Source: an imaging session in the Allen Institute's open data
# A three-minute spell of bursting in motor cortex, and a cell that falls quiet when water comes

For thirteen minutes, one neuron in a mouse's motor cortex controlled a water spout. The mouse succeeded on 29% of its early trials and on 96% from trial 32 onward. That looks like a neuron steadily learning its job, but the cells did something less tidy.

Success first improved while the neuron was almost silent, and a 3% rise in its faint, noisy baseline was enough to account for the gain. Then, nearly six minutes into the task, the neuron and two other cells became strongly active within a few trials of one another. For three minutes, bursts pulled the spout in quickly. The bursts then thinned out and the spout slowed, but the mouse went on collecting water.

Meanwhile, the cells that followed the trial most faithfully had no control over the spout. One of them was active while the mouse licked the dry spout and fell away within a second of water, although the tongue was still working fast.

## The circuit and the task

Layer 2/3 of motor cortex is a recurrent network, shaped by its own connections and by input from other brain areas. A brain–computer interface lets an experimenter pick one of its cells, the conditioned neuron, and make reward depend on that cell alone. In a large study of this task, mice raised the conditioned neuron's activity within tens of trials, most surrounding cells changed little, and brief bursts produced most of the spout's travel (Daie and colleagues, 2026, bioRxiv preprint).

This session comes from a head-fixed, three-month-old female, imaged about 19 times a second, 125 micrometres deep in primary motor cortex. Her neurons carried the red calcium indicator jRGECO1a (Dana and colleagues, 2018, PLoS One), the presumed source of the signals, though their colour was not recorded. She had also been injected to label noradrenaline axons from the locus coeruleus, but no signal here can be assigned to those axons. Her earlier training is not recorded.

Eight hand-picked patches were followed. Six gave the large, separate calcium transients expected of cortical neurons, and two unidentified ones were nearly flat. I call each clear transient a burst; individual spikes were not resolved. Activity is given as percent above a cell's baseline fluorescence, with peaks averaged over about a third of a second. A silent cell reads about 5% on this scale.

After a minute of recorded rest, the mouse ran 80 trials. Each began with a tone. Whenever the conditioned neuron's brightness passed a fixed threshold, the spout could step closer, and greater brightness made it step faster. Eleven steps of about 0.7 mm within ten seconds brought it to the reward position, where a lick released water. The next trial then waited until the neuron was quiet. Steps followed the neuron's signal by about 50 milliseconds. Leaving out the first trial, when every patch briefly brightened, and the unfinished last one, the mouse earned 62 rewards in 78 trials.

## Three cells woke up at nearly the same time

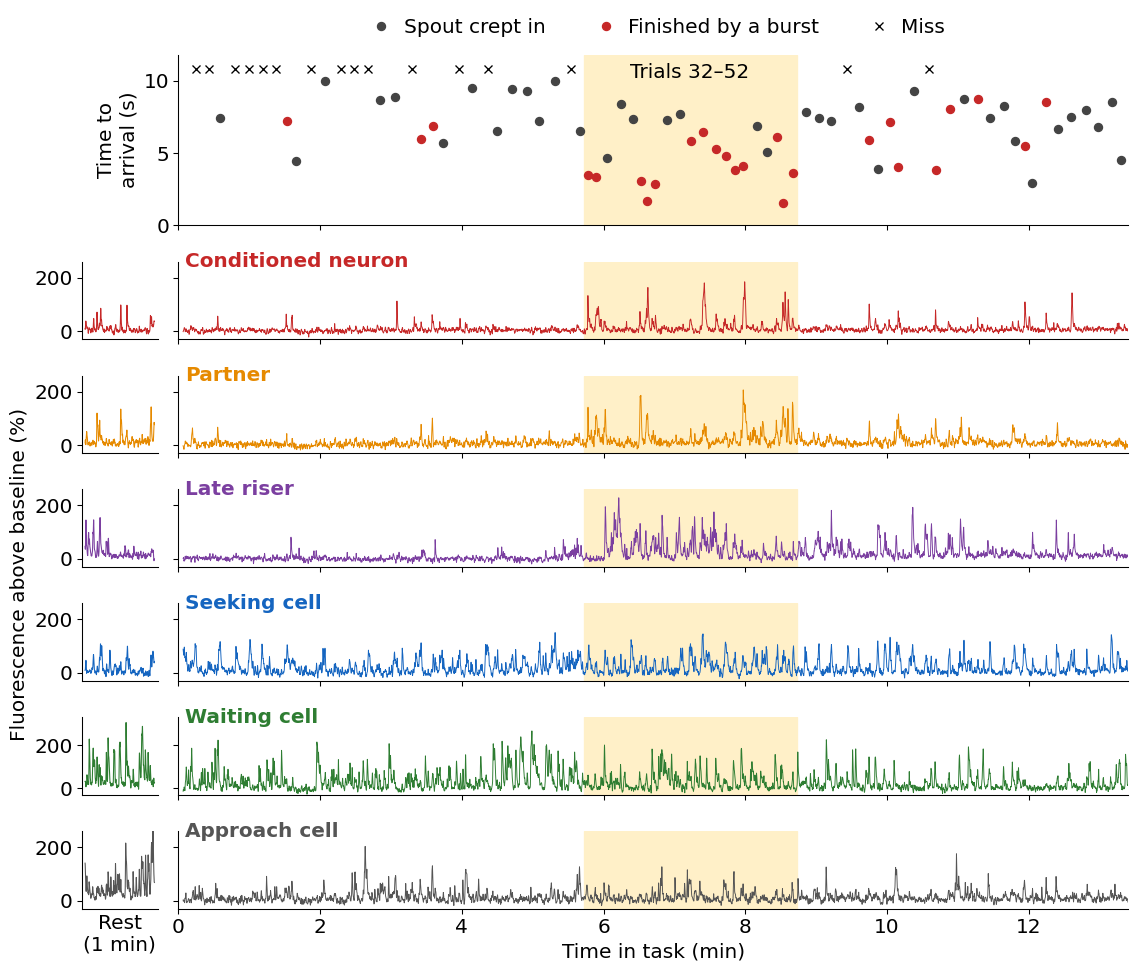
The top row shows how long the spout took to arrive on each trial. Below are the six cells, named for what they did, with the rest period at left.

During trials 2 to 31, the conditioned neuron burst only 1.9 times a minute, and it gave no burst at all in the last 100 seconds of that stretch. On trial 32 it suddenly rose 130% above baseline and delivered the spout in 3.5 seconds. Through trial 52 it burst 6.3 times a minute. All 21 of these trials succeeded, and the median arrival time on successful trials fell from 7.3 to 4.8 seconds. Bursts accounted for 56% of the spout's steps, up from 16%.

Two other cells changed with it. One, the partner, went from 1.2 to 5.3 bursts a minute. The other, the late riser, went from 1.9 to 8.7. The sharpest change in average activity fell at trial 31 for the partner, trial 32 for the conditioned neuron and trial 34 for the late riser. Each change was larger than expected from shuffled trial order (p about 0.01 or less). The conditioned neuron's burst count alone is too small to establish a sudden switch (p = 0.17). The remaining three cells showed no comparable increase.

The spell did not last. Over trials 53 to 79 the conditioned neuron fell back to 3.0 bursts a minute and the partner to 2.6, while the late riser stayed fairly active at 5.6. The mouse still succeeded on 25 of 27 trials, now in a median of 7.4 seconds. That is still a gain: counting misses as the slowest trials, the median was 10 seconds before the spell and 7.5 after it. I drew the boundaries of the spell after seeing the data, which flatters these contrasts.

A sideways slip of the brain does not explain the awakening: the image moved about 0.2 micrometres between the minute before and the minute after. Nor did the whole field brighten, since the two flat patches hardly changed. A shift in depth was not measured.

During the spell, the late riser's moment-to-moment correlation with the conditioned neuron was zero. Two cells that become active in the same minute but not in the same second probably share a slow change in drive. My guess is that the mouse changed its posture, effort or arousal. Noradrenergic and cholinergic axons carry such state signals across the cortex (Collins and colleagues, 2023, eLife), but neither pupil nor body was filmed here.

## The neuron's best burst rate resembled its resting rate

Before any reward was on offer, the conditioned neuron burst 6.6 times a minute, the partner 6.6 and the late riser 8.5. These are close to their rates during the spell, and the three cells burst 70 to 80% less in the early trials. The approach cell fell too, from about 15 bursts a minute to 5, and never recovered.

Whether the spell added anything new is unclear. The neuron's largest burst reached 95% above baseline at rest and 178% in the spell, but the spell offered more bursts to choose from, and the typical one was no taller. In the spell, 17 of 19 bursts began while they could move the spout, a part of the trial that filled 57% of the time. Yet the seeking and approach cells, which controlled nothing, had the same bias. The neuron never acquired a clear response to the tone.

One reading is that the mouse found a way back to a pattern it already had. That would need no new circuit, although the larger study did find connections changing with learning. The comparison is fragile. Rest lasted just 64 seconds and held seven of the neuron's bursts, and a cell picked for looking active will tend to look quieter afterwards. The late riser was quietening even before the task: seven of its nine resting bursts came in the first 22 seconds.

## Most rewards needed no burst

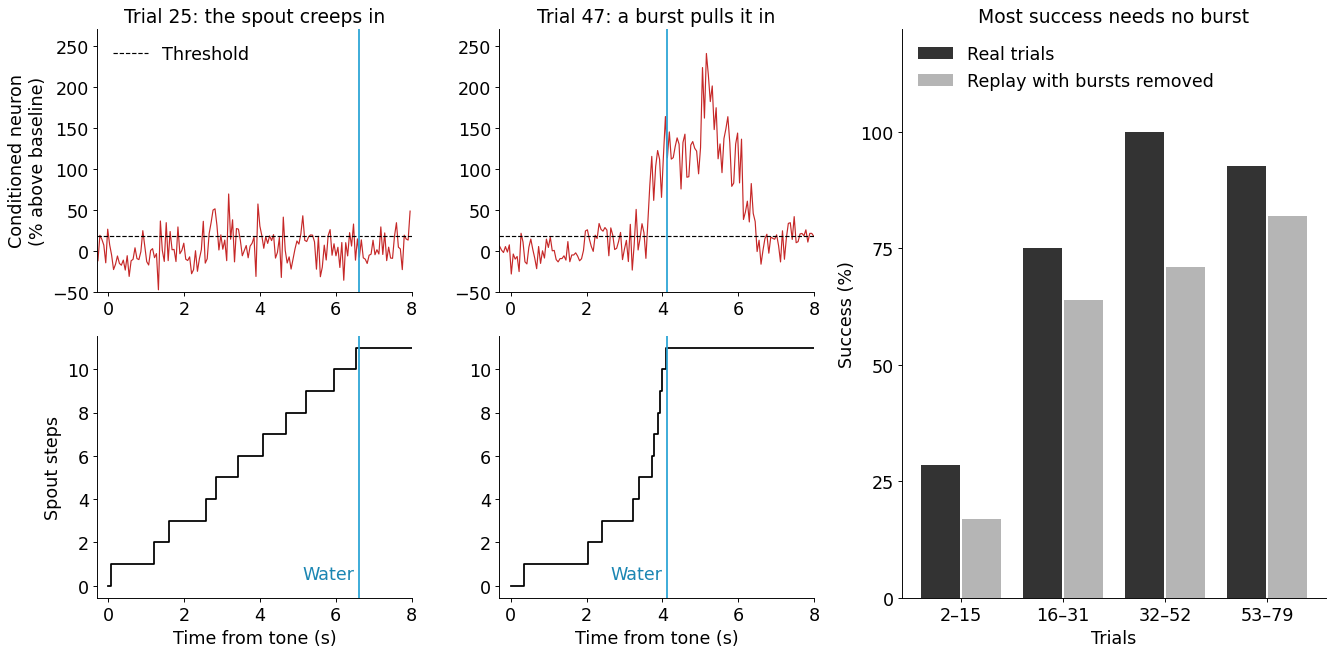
The spout could arrive in two ways, shown here frame by frame. On 25 successful trials a burst carried it through the last step, as in the middle panels. On the other 37 it crept in, as on the left, though an earlier burst had helped on about a dozen. Across the session, 70% of its steps were taken outside any clear burst.

The reason is that the threshold lay only about one noise standard deviation above the neuron's quiet level. Even early on, with no burst under way, the signal crossed it in 14% of frames. This flicker brought the spout most of the way, and every failed trial still made at least six of the eleven steps. A small push could therefore turn many failures into successes.

That push came before the bursts did. Between trials 2–15 and trials 16–31, the neuron's quiet level during trials rose by 2.7%, and success rose from 29% to 75%. Bursts still made only 15% of the steps.

A simple replica of the spout's stepping rule, tuned on these trials, reproduces 72 of the 78 real outcomes. Fed the neuron's signal with the bursts cut out, it succeeds on 17% of attempts in the first period and 64% in the second. By the end of the session it succeeds on 82%. Merely adding 3% to the earliest quiet signal raises success from about 15% to 57%.

The source of the small rise is unknown. It could be sparse firing too weak to resolve, which would be a real if modest kind of learning. It could also be light from surrounding nerve fibres, or optical drift. The partner, the approach cell and one flat patch brightened by 2 to 5% over the same period, while the other patches changed less. The early improvement therefore cannot be credited to the neuron with any confidence.

Such easy water may also explain why the spell faded. The mouse earned 2.8 rewards a minute before the spell, 7.0 during it and still 5.4 afterwards, with half the burst rate. Thirst was probably waning too: licks per reward fell from 16 early in the session to 12 late. The image also drifted about 2 micrometres after the spell, which could have hidden some bursts.

## The conditioned neuron had a partner from the start

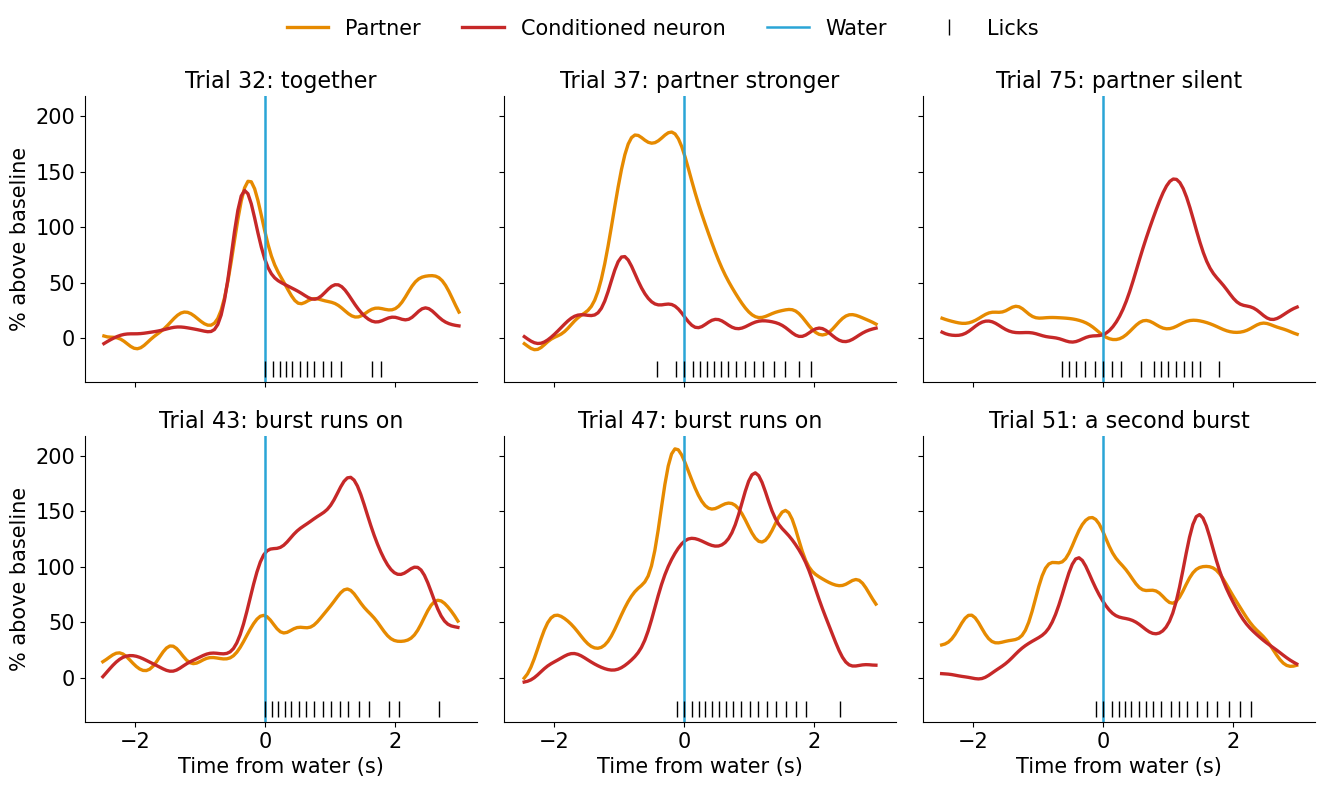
The conditioned neuron and its partner often rose together, with no lag resolvable at 50 milliseconds. Of the conditioned neuron's 44 bursts, 23 overlapped a burst in the partner, against 11 expected by chance. Their correlation over the task was 0.60, against 0.27 or less between the conditioned neuron and any other cell.

This session's rewards did not create the pairing. The correlation was already 0.63 at rest, although the seeking cell then followed the conditioned neuron just as closely (0.64). The pair's correlation fell to 0.35 in the quiet opening trials, reached 0.69 in the spell and returned to 0.38. Those swings need not mean changing connections: noisy signals correlate better when shared events are larger and more frequent.

The two are unlikely to be one cell seen twice. Their frame-to-frame noise was independent, and they took turns at being the stronger. On trial 37 the partner stayed high after the conditioned neuron had dropped, and on trial 75 the conditioned neuron burst without it. Some leakage of light between them remains possible.

The likeliest mechanism is shared input, perhaps reinforced by local connections. In this region, more strongly correlated cells tend to be more strongly coupled (Daie and colleagues, 2026). The reward rule named one cell, but my guess is that the mouse recruited an existing group.

## The largest bursts peaked after the water had arrived

A strong burst needed only about half a second to pull the spout through its remaining steps, so any long one was bound to outlast its use. Over the session, 58% of the neuron's burst signal came when it could no longer move the spout.

About four in five of the bursts that finished a trial were brief and peaked by the time water came. The exceptions were the neuron's five largest, counting both height and length, all within the spell. Each passed 50% above baseline 0.3 to 1.3 seconds before water and peaked 0.9 to 1.7 seconds after it. Three stayed high throughout, as on trials 43 and 47 above. The other two were really double: the signal fell by about two thirds and then rose afresh, as on trial 51.

The indicator's afterglow can halve in under 0.2 seconds (Dana and colleagues, 2018) and cannot produce a higher peak a second later, so the neuron must have fired during drinking. Its two tallest bursts outside the spell, on trials 17 and 75, began only after water. Yet water alone was not usually enough to drive it: on the 37 trials where the spout crept in, it averaged 6% just before reward and 7% after.

Reward therefore did not reliably start the neuron or stop it. The long bursts may accompany a movement that takes a few seconds to finish, or be sustained by recurrent excitation.

## One cell rose with dry licking and fell after water

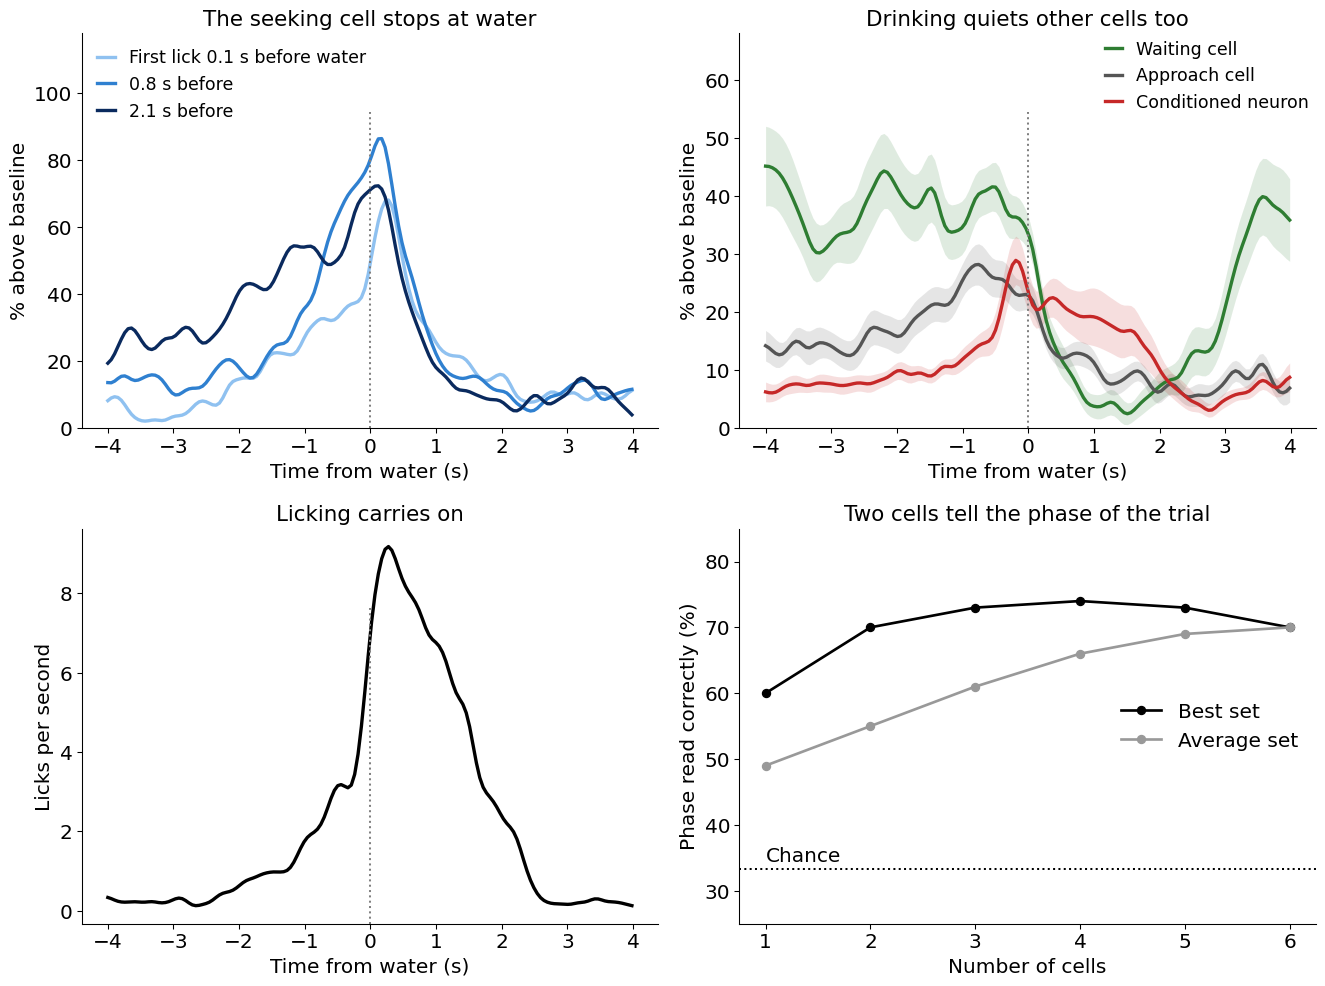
The most reliable cell in the field was the seeking cell (upper left). It climbed as the spout came within reach and the mouse began to lick, rising from 13% a few seconds earlier to 63% around the moment of reward. It rose on 58 of 62 rewarded trials. It peaked about 0.2 seconds after water and had fallen halfway by 0.6 seconds, when the mouse was still licking about seven times a second (lower left; lick recording usually paused at 2.3 seconds).

Its rise did not need water. It was active in all 11 bouts of licking that went unrewarded. Nor did it simply count licks. On 38 trials the mouse licked the dry spout repeatedly just before reward. At 3.9 dry licks a second the cell stood at 57%, but during drinking, at 5.8 licks a second, it stood at 17%, lower on 36 of the 38.

The fall was not fatigue after a fixed time either. Whether the first lick came on average 0.1, 0.8 or 2.1 seconds before water, the cell fell halfway 0.6 seconds after water. When the spout stayed dry for over two seconds, the cell was still at 52% during the second second of the bout. When the first licks were rewarded, it had dropped to 20% by then.

The cell reached 60 to 65% whether the spout had crept in or been pulled by a burst, and before, during and after the spell. Brain motion could account for about 10% of its variance, more than for any other cell (4% at most). Yet the contrast between seeking and drinking remained, 45% against 11%, at moments when the brain was nearly still.

Seeking is a description, not a proven function. The cell also burst six times in the minute of rest, with no water on offer, almost its rate in the task. It might accompany a movement, such as the tongue reach or postural effort needed for a distant spout, which ends when drinking settles into a rhythm. An expectation that water cancels fits the resting bursts less well. Water also coincides with the end of the spout's movement, which could supply the stop signal.

## The cells marked out the trial, and two read it as well as six

The cells became active in a loose order. The waiting cell came on around the start of a trial and fired irregularly while the spout travelled. The approach cell and the late riser peaked about 0.8 seconds before water, though both timings were variable. The conditioned neuron and its partner peaked about 0.2 seconds before water, a timing largely forced by the task because the neuron's bursts bring the reward. The seeking cell came last. This order of averages does not show one cell driving the next.

All but the conditioned neuron then fell during drinking, but three of the five merely returned to their level during the spout's travel. The approach cell dipped slightly below that level, and only the waiting cell was nearly silenced (upper right), dropping from 11 bursts a minute to about two. It also fell during unrewarded licking, so licking itself may suppress it. Its return at the next tone followed rewards but not misses, which suggests release from suppression more than a response to the tone. Local inhibition or the withdrawal of movement-related input could each produce this lull.

One second of activity partly distinguished three phases in held-out trials: just after the tone, just before water, and drinking (lower right). With chance at 33%, the seeking cell alone scored 60%. Adding the waiting cell gave 70%, the same as all six together. The conditioned neuron alone scored 44%.

## What this session adds

Six selected cells in one mouse cannot say how common any of these types are. They do show two kinds of activity side by side. One was a rhythm of waiting, seeking and drinking that ran through the whole session, though the waiting cell weakened late. The other came and went over minutes and included the neuron that the reward depended on. The success rate revealed little about either. It rose before that neuron began bursting in earnest and stayed high after the bursts had thinned, and the speed of the spout was the better sign of when the neuron had taken over.

